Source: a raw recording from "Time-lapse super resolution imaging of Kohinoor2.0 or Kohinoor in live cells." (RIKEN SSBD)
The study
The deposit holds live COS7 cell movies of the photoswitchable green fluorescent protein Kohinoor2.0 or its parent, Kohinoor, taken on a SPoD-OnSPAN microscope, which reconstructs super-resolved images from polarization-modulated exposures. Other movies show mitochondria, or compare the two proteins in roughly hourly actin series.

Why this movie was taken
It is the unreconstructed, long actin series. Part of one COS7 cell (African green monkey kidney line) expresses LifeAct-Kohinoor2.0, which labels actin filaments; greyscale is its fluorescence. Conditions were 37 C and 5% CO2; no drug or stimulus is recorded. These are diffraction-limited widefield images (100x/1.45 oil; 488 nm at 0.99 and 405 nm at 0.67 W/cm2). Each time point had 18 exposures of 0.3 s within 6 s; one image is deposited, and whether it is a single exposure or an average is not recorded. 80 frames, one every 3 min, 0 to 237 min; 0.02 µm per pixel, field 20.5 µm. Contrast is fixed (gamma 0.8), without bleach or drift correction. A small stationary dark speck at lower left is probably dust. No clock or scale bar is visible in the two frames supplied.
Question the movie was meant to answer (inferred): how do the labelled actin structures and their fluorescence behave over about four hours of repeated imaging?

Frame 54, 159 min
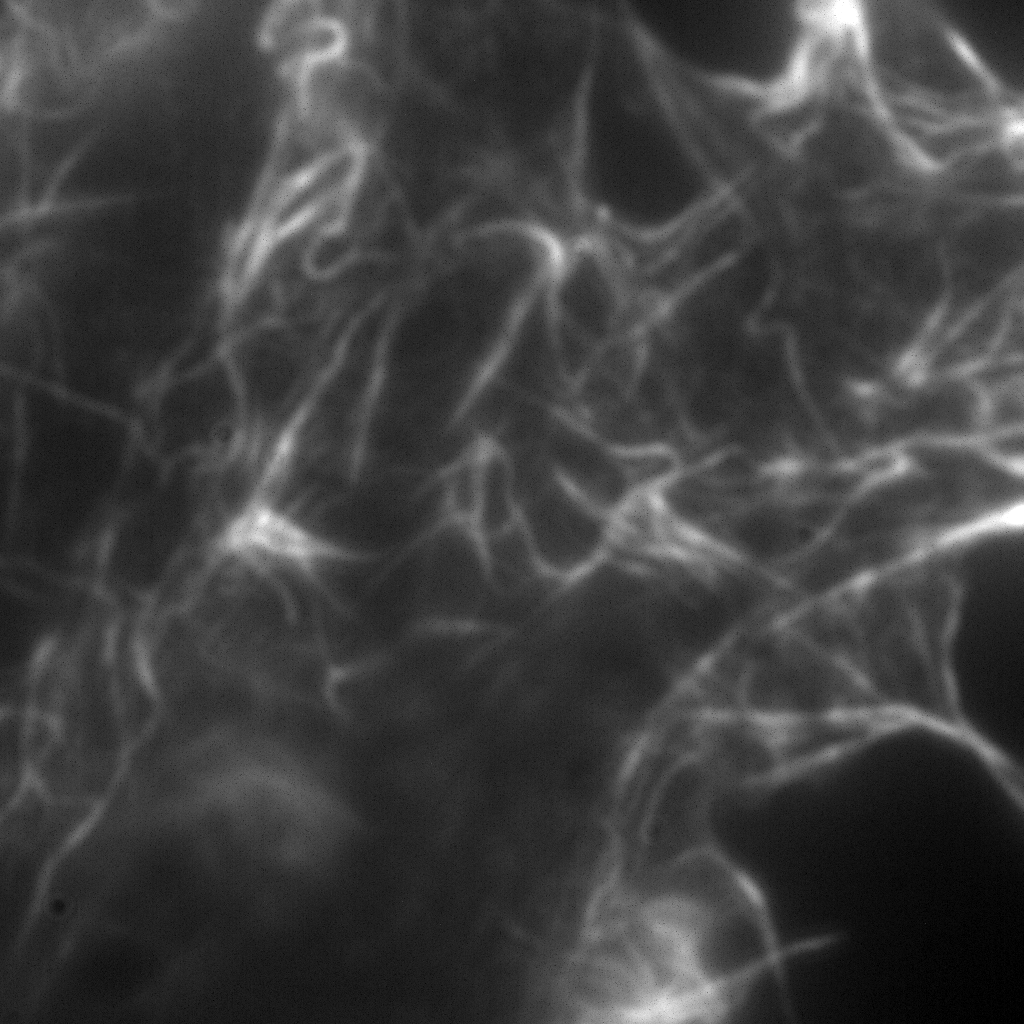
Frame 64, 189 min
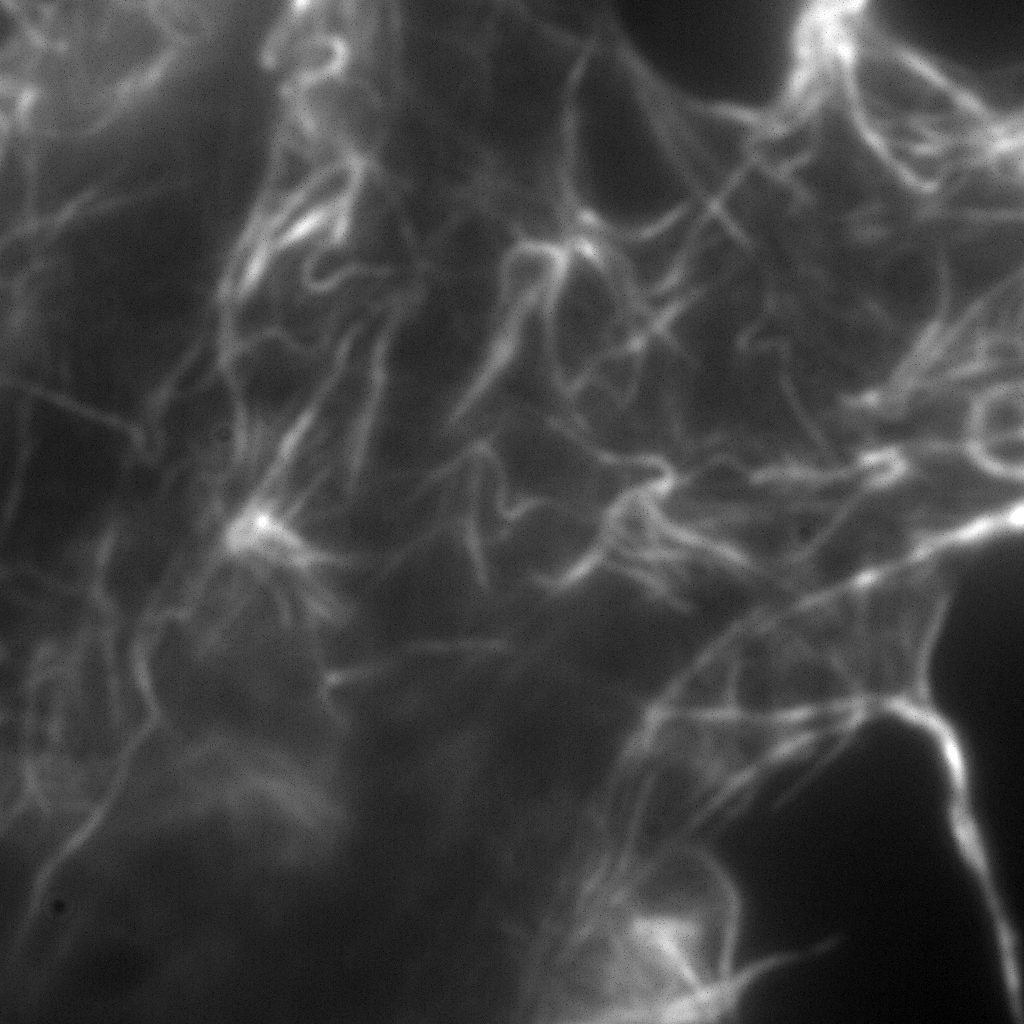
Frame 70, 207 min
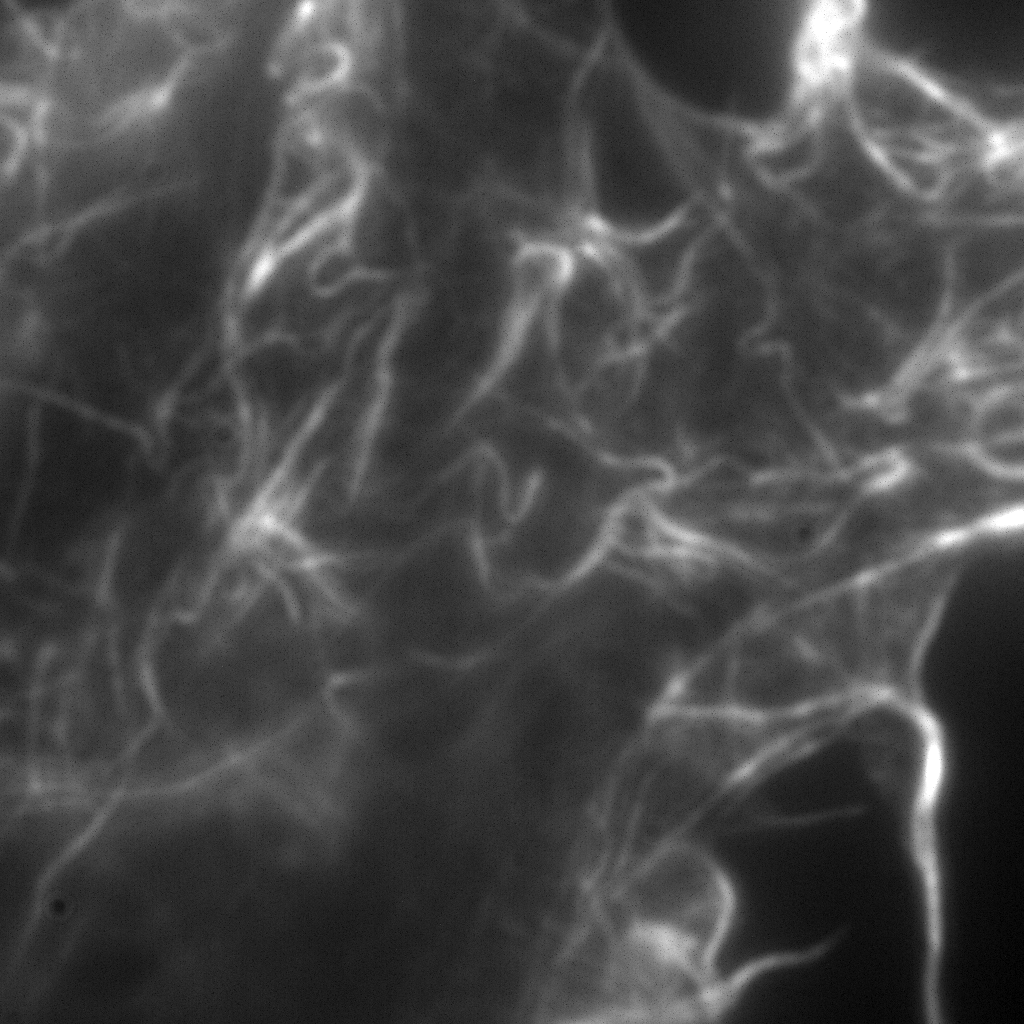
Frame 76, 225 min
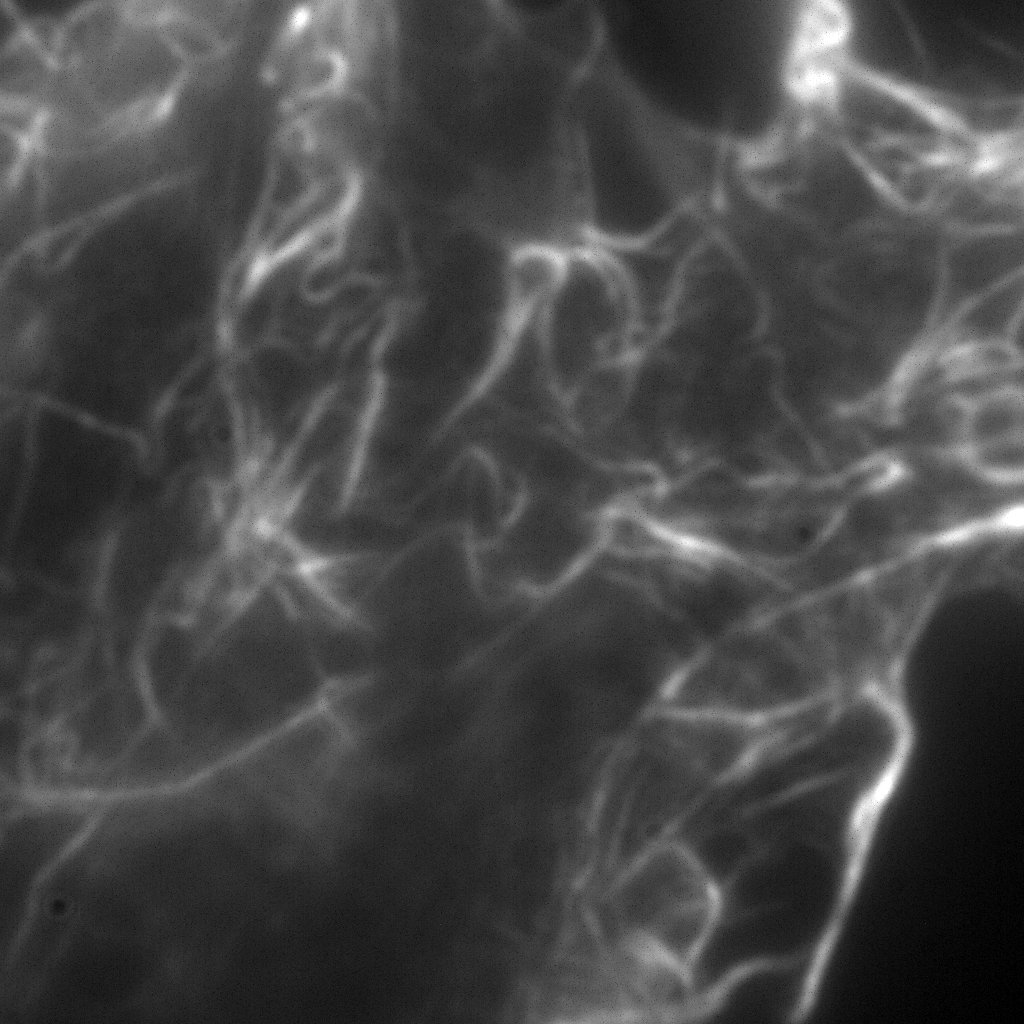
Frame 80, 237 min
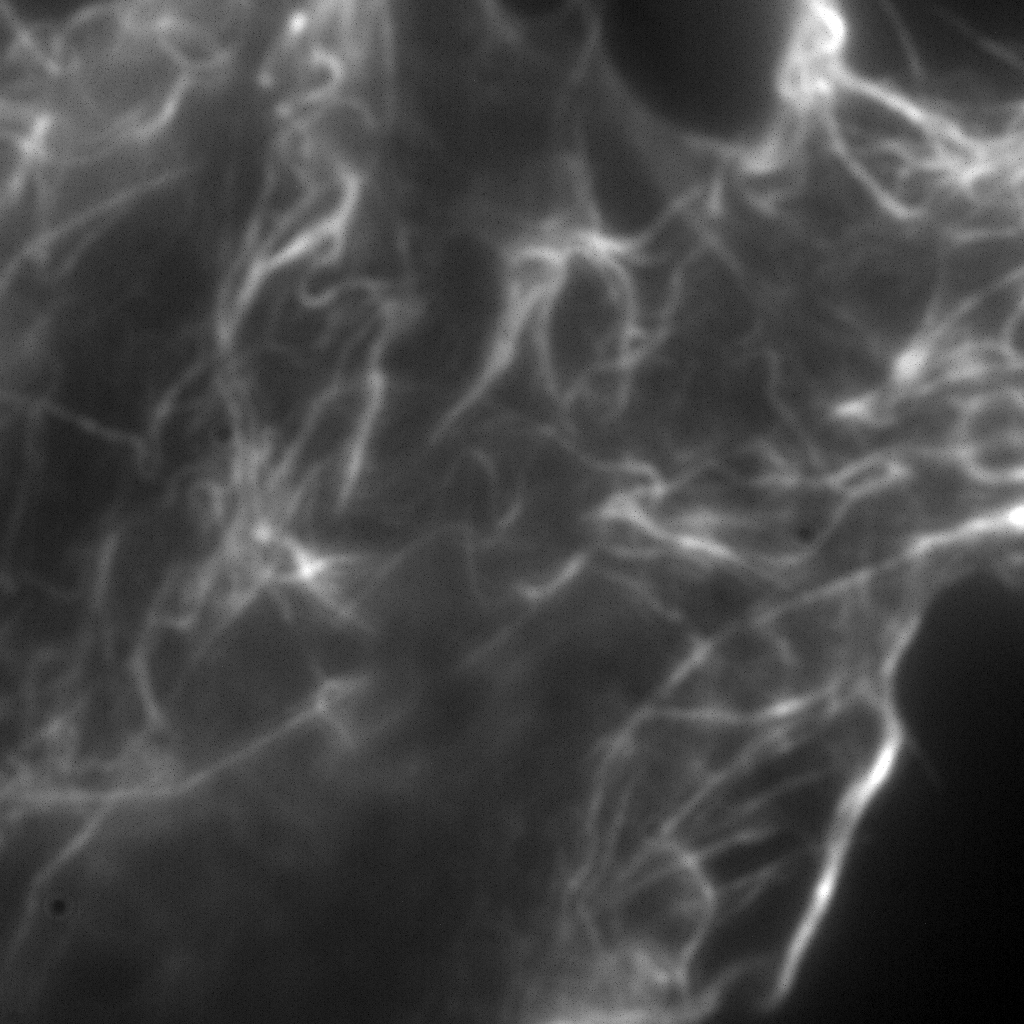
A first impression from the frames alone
A filopodium-like stem swings through a right angle or more about a hinge and encloses a pocket. At about 135 min the outer stem continues the shaft outward. By 174 it points steeply toward the lower node, by 207 it runs roughly perpendicular to the shaft, and by 225 to 237 it slants back under the web to meet or overlap the lower node's spike. The bend stays near the rib junction while the inner shaft barely turns, so rotation is concentrated at a hinge. The sweep lasts about 100 min and crosses empty space, unlike the small, fast waving known for single filopodia. Ribs and faint sheet then fill the enclosed angle. The inference is that the cell may close a marginal gap by folding one rib across it, rather than by advancing or purse-stringing the concave edge. Pull from sheet tension on the inner side, asymmetric actin flow at the base, or an adherent tip outside the field are all possible.

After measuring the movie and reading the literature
Actin spike folds back and encloses a pocket
A long actin-filled spike at one cell's edge was crossed by a second spike, the two became indistinguishable, and the resulting bundle swung about its base over roughly 70 minutes until it bordered a bay of empty space, which thin cell sheet and small ribs partly filled.

What moves the stem could not be tested here, and two measurements that might have hinted at it disagree. What is seen is narrower than the first reader's claim, but real.

At the lower-right edge of this one COS7 cell, a shaft carried by ribs runs into empty space. Until 150 min its outer stem lies about 20 degrees below the image horizontal. A second spike then grows down from the upper rib, meets the stem at 141 min, projects beyond it, and is indistinguishable from it by about 160. The step from 20 to 45 degrees falls here, so it is not a simple swing. Fusion is inferred: widefield cannot exclude bundles at different heights, and summed intensity was too variable to decide.

From 165 min one bundle can be followed in every frame. Its distal part turns from 46 to 114 degrees by 237 min, in two bursts, staying sharp. The bend drifts about 0.9 um inward. Six of nine rotation centres lie near the junction, three do not. The distal line is usually ahead of the near-bend fit, yet beyond the bend the nearer band usually leads. Base, tip and side forces therefore all remain open.

Inner-side brightness near the hinge was flat from 168 to 192 min and then rose, later farther along the stem. Visible sheet thus follows the first burst, and is an unlikely starter; it coincides with the second, and may help there.

I counted 13 spikes at this edge by eye. Most sweep or join neighbours, some turning the opposite way. Four fold back; two enclose a bay, the other being the lower-node spike, which turned from about 25 to 116 degrees. Two of 13 argues against a regular closing route.

Could the data format create this? Frames are probably averages of 18 exposures over 6 s, which cannot make an hour-long swing. Projection could make crossing look like fusion, and the cropped field hides the tip until 228 min. Whole-image motion cannot turn one stem locally.

The passages read of the source paper do not mention the event. Lateral filopodial motion, reversal, collision and zipper-like joining are established; the nearest paper opened is PMC2910478, with PMC7296148. What remains new is the slow fold of a long spike around a bay that sheet partly fills. That is a larger, slower case of known behaviour in one cell. A dedicated gap-closing function is untested.

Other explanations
1. Inner-sheet tension. Against as starter: the distal line had gone from 46 to about 75-77 deg before the inner-side signal rose. For a later role: the second burst (201-222 min) coincides with sheet spread. LifeAct may miss thin membrane. Starter 0.1; contributor after 200 min 0.4.
2. Off-field tip towed by adhesion, debris or another cell. For: tip unseen until 228 min; near-bend lag in a check. Against: no partner at the visible tip; the second, mostly in-field spike turns the same way. 0.2.
3. Different spikes at successive angles. Applies to the first step, 141-162 min. For the later swing 0.05, from continuity.
4. Twist-driven sweeping (PMC8960877). For: bending, sweeping. Against: stays in focus, one direction, over an hour. 0.1.
5. Passive fall onto glass. The shaft was blurred distally at about 63-87 min but sharp well before the swing. 0.05.
6. Crossing without fusion, at different heights. The widefield image cannot exclude it; summed intensity did not test it (51-101 before or during convergence, 55-86 after). 0.25.
7. Light stress on the edge. No unexposed control; the authors report no sign of phototoxicity. 0.1.

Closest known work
Nearest: PMC2910478 (opened in passages). Filopodia move laterally along the lamellipodium or toward the cell body, reverse direction, and it cites frequent collision and fusion. Same: sideways and inward motion, joining. Differs: minutes-scale, lamellipodial bundles; no passage returned shows a free spike folded past a right angle around a bay. Left as new: the slow scale, the fold in 2 of 13 spikes that enclosed a bay, and sheet spreading from the hinge.
PMC7296148 (opened in passages): fibroblast actin bundles drift with retrograde flow, collide, merge like a zipper, then buckle or change angle. Differs: about 1 um bundles in disk-shaped cells; no enclosed pocket.
PMC8960877 (opened in passages): filopodial tips sweep or rotate about the base with buckling from shaft twist. Differs: 3D rotation, displayed over about 400 s.
PMC4167701 (search opening only): filopodia shaft adhesions mature with local lamellipodium advance.
PMC4309897, PMC4510701 (search openings only): multicellular gap closure by crawling or actin cable.

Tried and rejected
Against or uninformative: the band-angle and lag tests name no leading part of the stem. Summed intensity fluctuates too much to test fusion. Outer-side values are missing in many early frames, where the band ran off the image. The distal-lead result of a check was missing from my first report, as was the coincidence of the second burst with sheet spread. The fixed-region dark fraction rose from 0.44 to 0.71 before falling and includes stem glare, so the stem-side measure replaces it. A whole-stem line fit mixed shaft and stem at frames 63-70 (RMS about 30 px) and was replaced. The tracer jumped ribs at frames 63-70. First drift estimate repeated on band-passed images. The kymograph gives no clean flow. In-field stem intensity is confounded by the stem entering the field. Lower-spike end points and the 13-spike count are by hand. No matching fold was found in searches of titles and abstracts.

